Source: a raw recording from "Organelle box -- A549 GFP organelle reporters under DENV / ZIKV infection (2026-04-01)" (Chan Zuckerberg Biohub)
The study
Live human lung adenocarcinoma A549 cells, each well carrying one GFP-tagged organelle marker (SEC61B, TOMM20, EEA1 or CLTA), were imaged in 3D by spinning-disk confocal, either uninfected or with Dengue or Zika virus, in two replicate wells per condition.

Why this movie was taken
It is one uninfected control field (well A1) among 18 control, 18 Dengue and 17 Zika fields with this marker, collected to compare organelles over time with and without virus. It was not chosen for what it shows and may be uneventful. Left: GFP-SEC61B, an endoplasmic reticulum marker, as the archive's maximum projection (may not span the cells' whole depth; gamma 0.7, fixed contrast, brightest parts can saturate). Right: label-free phase, one plane, reconstructed from brightfield. Four frames, at 0, 6, 12 and 18 h after the first; filming began a few hours after virus was added to the infected wells. 0.352 µm per pixel. There is no nuclear or infection channel, and no added correction for bleaching, drift or focus. Cells can move, divide or detach unseen between frames; fields of one well may overlap.

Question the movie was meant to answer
Without virus, what do the endoplasmic reticulum signal, cell shape and cell number do over 18 h, as a baseline for infected wells?

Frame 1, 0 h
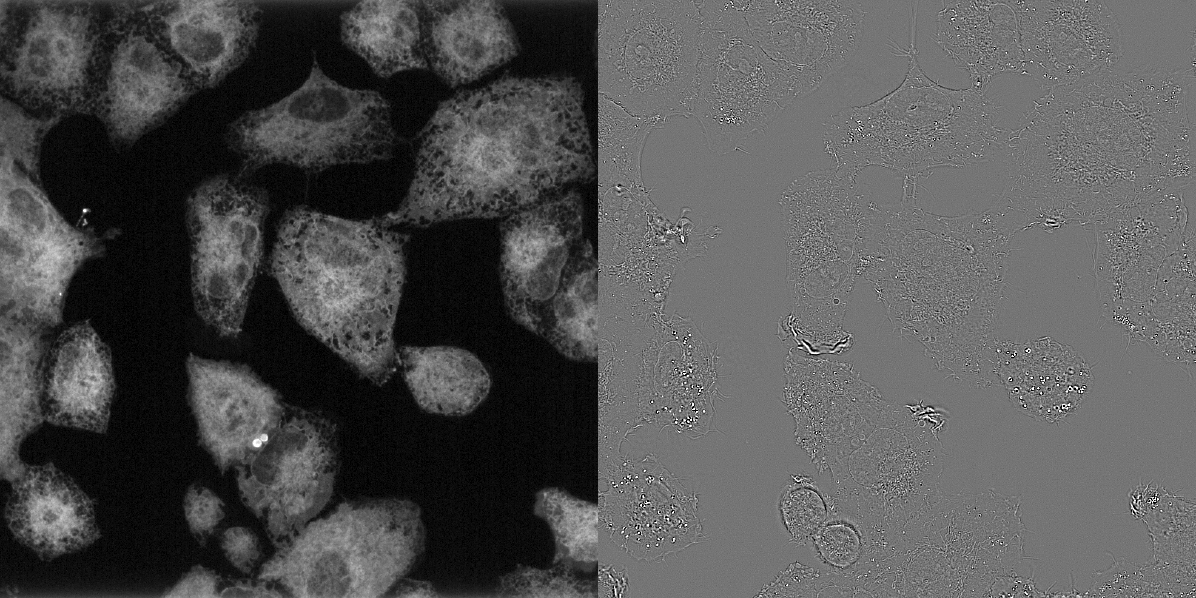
These A549 cells, a human lung adenocarcinoma line, carry GFP on SEC61B, a subunit of the Sec61 translocon through which new secretory and membrane proteins enter the endoplasmic reticulum (ER). The ER is one continuous membrane system, running from the nuclear envelope through dense perinuclear membrane into peripheral tubules that are constantly remodelled. Dengue and Zika viruses are known to make their proteins on this membrane and fold it into replication sites, so this uninfected field shows how much ER signal, cell shape and cell number vary without virus.

At the start the cells are subconfluent, mostly well spread, and joined in places by thin processes. Their ER looks normal: the marker is densest around dark, ER-excluded nuclei and opens toward the edges into a lacy network, whose gaps probably hold mitochondria, vesicles or lipid droplets. Signal differs between cells, which may reflect expression or thickness as much as ER amount. One elongated cell has several rimmed dark compartments, suggesting a lobed or fragmented nucleus, a reminder that nuclear irregularity occurs here without infection. Two small, rounded neighbours with sharp phase outlines could be daughters that have just divided and not yet respread, though poorly attached cells would look similar.

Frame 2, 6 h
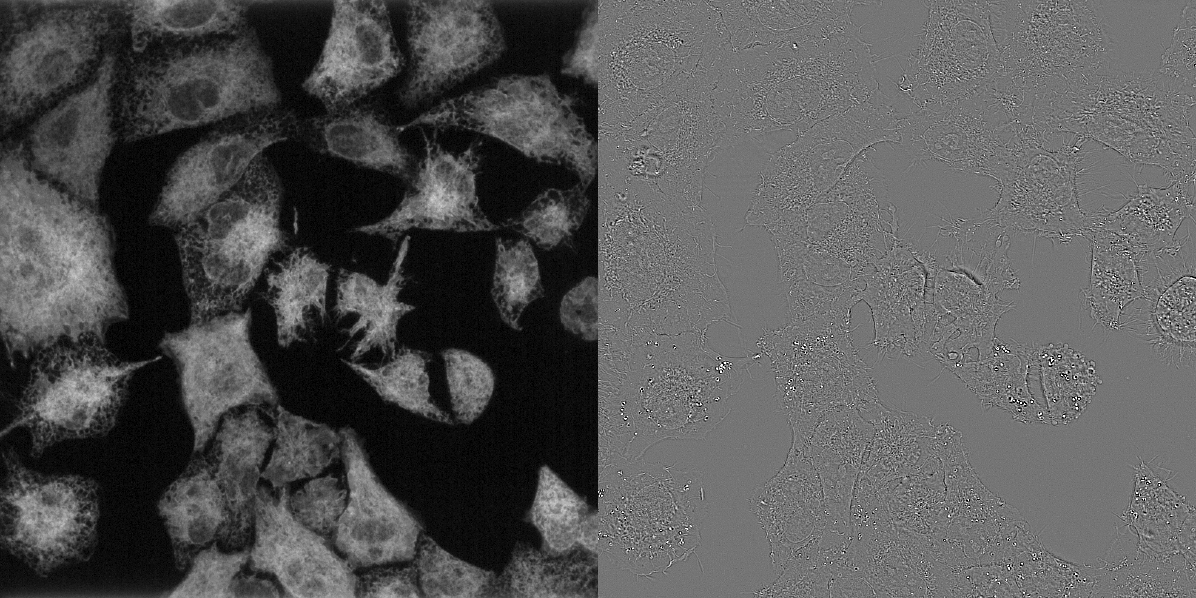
The population is growing and rearranging: more cells occupy the field at 6 h, and their ER now covers about 63% of it, up from 56%, through probable divisions and perhaps cells moving in. The large central cell has been replaced by two smaller ones facing each other across a straight, ER-free gap, and the granular cell below it by a similar pair, about 7 µm apart in the ER signal. Both look like daughters of divisions completed between frames, though six hours is too long to prove lineage. In the central pair the ER reaches outward in ragged strands, probably as tubules follow microtubules into respreading edges.

The two rounded neighbours have lost their sharp outlines, and spread cells now fill that area, favouring recent daughters over dying cells. A newly rounded cell at the field's edge is probably in mitosis: its ER surrounds an irregular, ER-poor centre without a rimmed nucleus, and fine retraction fibres still tie it to the substrate. What is probably the earlier lobed-nucleus cell now shows two large ER-rimmed compartments flanking dense ER, so it may be binucleate; the nucleus beside it carries an ER-positive line, probably a fold.

Elsewhere perinuclear ER and lacy periphery persist without a uniform change in signal, so strong shape and ER-texture changes belong to the uninfected baseline.

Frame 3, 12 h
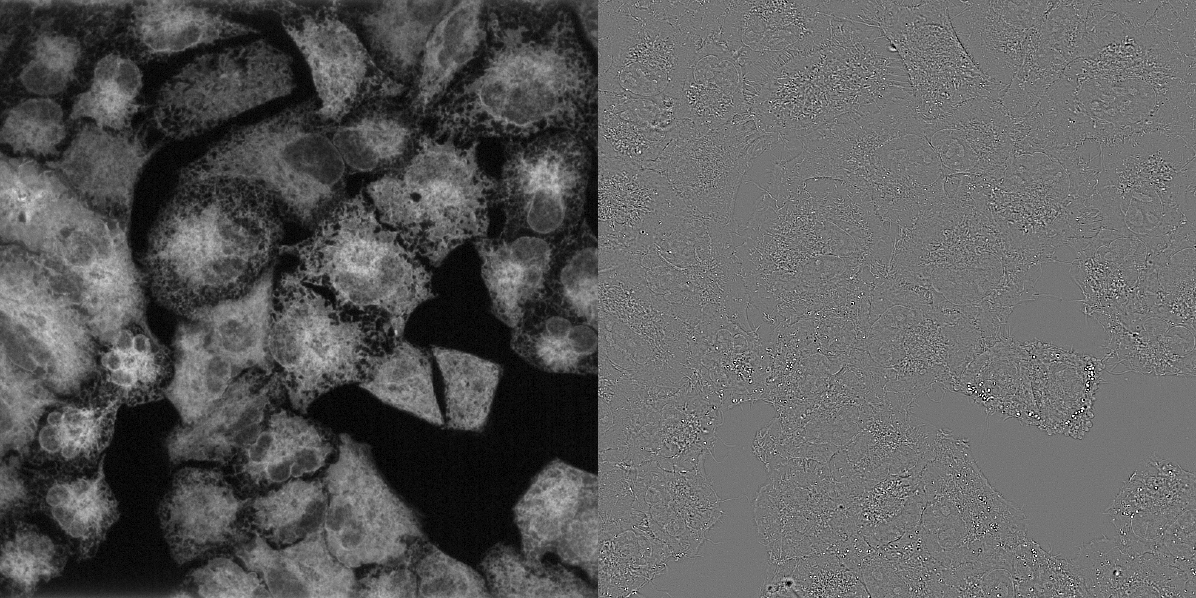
The population keeps filling its free space through respreading, probable divisions and perhaps cells moving in: ER now covers about 81% of the field, against 63% at 6 h, although a broad clearing and several smaller ones remain. The central pair has broadened into two flat cells whose ragged ER strands are now wide, lacy networks, as expected if tubules extend and branch into spreading edges. The pair below has flattened too, and its straight ER-free gap has narrowed from about 7 to 4 µm. In phase a single border now runs between the two where a smooth strip lay before, so they probably touch while their ER stops short of the shared border.

The probable binucleate cell still has two ER-rimmed compartments beside dense ER, which supports that reading. At lower left, two spread cells at 6 h have given way to four smaller ones, probably daughters. Some of these, and a cell in the lower cluster, contain clustered, rimmed compartments, suggesting lobed or fragmented nuclei, perhaps from faulty mitosis or from daughters whose nuclei have not yet rounded up, although vacuoles are possible without a nuclear marker.

The rounded edge cell is gone; spread cells occupy that area and may include its daughters. Many cells look lacier, so perforated ER and irregular nuclei can occur without virus.

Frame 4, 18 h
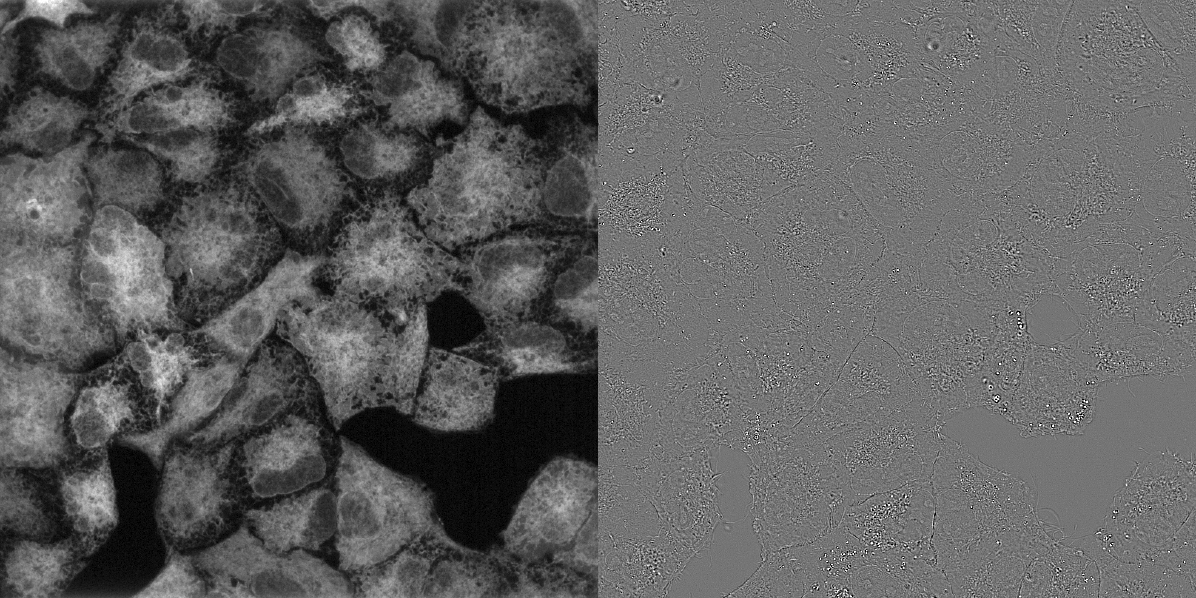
The monolayer is closing by crowding and rearrangement: ER covers about 90% of the field, against 81% at 12 h, the curved clearing beside the probable binucleate cell is gone, and more, smaller ER profiles pack the upper half. Divisions, immigration and spreading could all contribute. A broad clearing still remains near the straight-gap pair.

Crowding reshapes individual cells. Near the centre, a broad patch of uniformly dense ER that held two nuclei at 12 h has become a narrow diagonal band about 90 µm long, either one binucleate cell or two cells end to end, probably squeezed or migrating between neighbours. The straight-gap pair is still there: its gap has narrowed to about 2 µm, and one member now appears as an upright strip pressed between its partner and a broad lacy cell. One central nucleus carries a thin SEC61B-positive line, as another did at 6 h, suggesting a fold in the nuclear envelope, which is continuous with the ER, although ER above or below it could project the same way.

Where cells held clustered, rimmed compartments at 12 h, the compartments are now mostly fewer and larger, and the lower-cluster cell seems to have one long nucleus nearly 30 µm across. If these are the same cells, lobes have probably smoothed out or come into line, and the irregularity was neither quickly lethal nor always fixed. A large cell on the left shows a new-looking group of such compartments.

Without virus, then, ER signal stays uneven but shows no uniform rise or collapse, cell number increases, and no widespread rounding or loss appears.

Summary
The ER is one membrane network, running from the nuclear envelope through dense perinuclear membrane to peripheral tubules, and it reshapes as A549 cells spread, divide and press together. At 0 h most cells are well spread but subconfluent, with dense perinuclear SEC61B and lacy edges. By 6 h there are more, often smaller cells, one probably mitotic. Two facing pairs replace single cells, probably after unseen divisions, and one pair has ragged ER strands reaching outward. By 12 h that pair has broadened and its strands have become lacy networks, as expected if tubules branch into spreading edges. Other cells contain clustered, ER-rimmed compartments, which are mostly fewer and larger at 18 h. By then cells crowd the upper half and a central patch lies squeezed into a diagonal band, while one broad clearing remains. At six-hour spacing, divisions, migration and the tubule dynamics themselves are inferred, and matching a cell between frames, including the probable binucleate one, is tentative.

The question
Largely answered for this field. By eye, counting cells cut by the edges, there are about 27, 35, 45 and 50 cells at 0, 6, 12 and 18 h. That near-doubling fits a published A549 inter-mitotic time of about 21 h (PMC4964947), though division and immigration cannot be separated here. ER covers about 56, 63, 81 and 90% of the field, so total signal rises by roughly two-thirds, yet mean SEC61B per covered area changes by only about 6%. Three other uninfected fields, in both wells, also gain cover with nearly steady signal per area. Shapes shift from separated to packed, with transient rounding at 0 and 6 h and no widespread loss. Lacy ER and irregular nuclei occur without virus, in those fields too. Per-cell amounts are unmeasured, and bleaching, focus or thickness could offset a real change.

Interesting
1. Several cells at 12 h hold clustered ER-rimmed compartments, which in the matching cells at 18 h are mostly fewer and larger. They are probably lobed or fragmented nuclei, either from faulty mitosis or in young daughters whose nuclei later smooth out; vacuoles are less likely, because lobed nuclei are common in other control fields. I am moderately confident they are nuclear. Truly multinucleated cells stop proliferating in other lines (PMC8035210), so a live DNA dye, a lamin marker and imaging every few minutes would show which kind these are.

2. One pair keeps a straight ER-free gap that narrows from about 7 to 4 to 2 µm over 6 to 18 h. Their shared border, perhaps rich in cortical actin after division, may exclude ER until it slowly fills in. The narrowing is clear, its cause uncertain. Membrane, actin and E-cadherin labels, with z-stacks, would test this.

3. From 0 h onward some cells have an off-centre nucleus beside a dense SEC61B patch. In other cells perinuclear ER is positioned asymmetrically by proteins binding centrosomal and perinuclear microtubules (PMC8732269), although a thicker region would also look brighter in projection. This matters because Zika infection is reported to concentrate ER in perinuclear replication compartments (PMC10754076), so one-sided dense ER alone would not identify infection. Confidence in the cause is low to moderate. Centrosome and Golgi markers, a volume marker, brief nocodazole treatment and a viral protein stain could separate these.

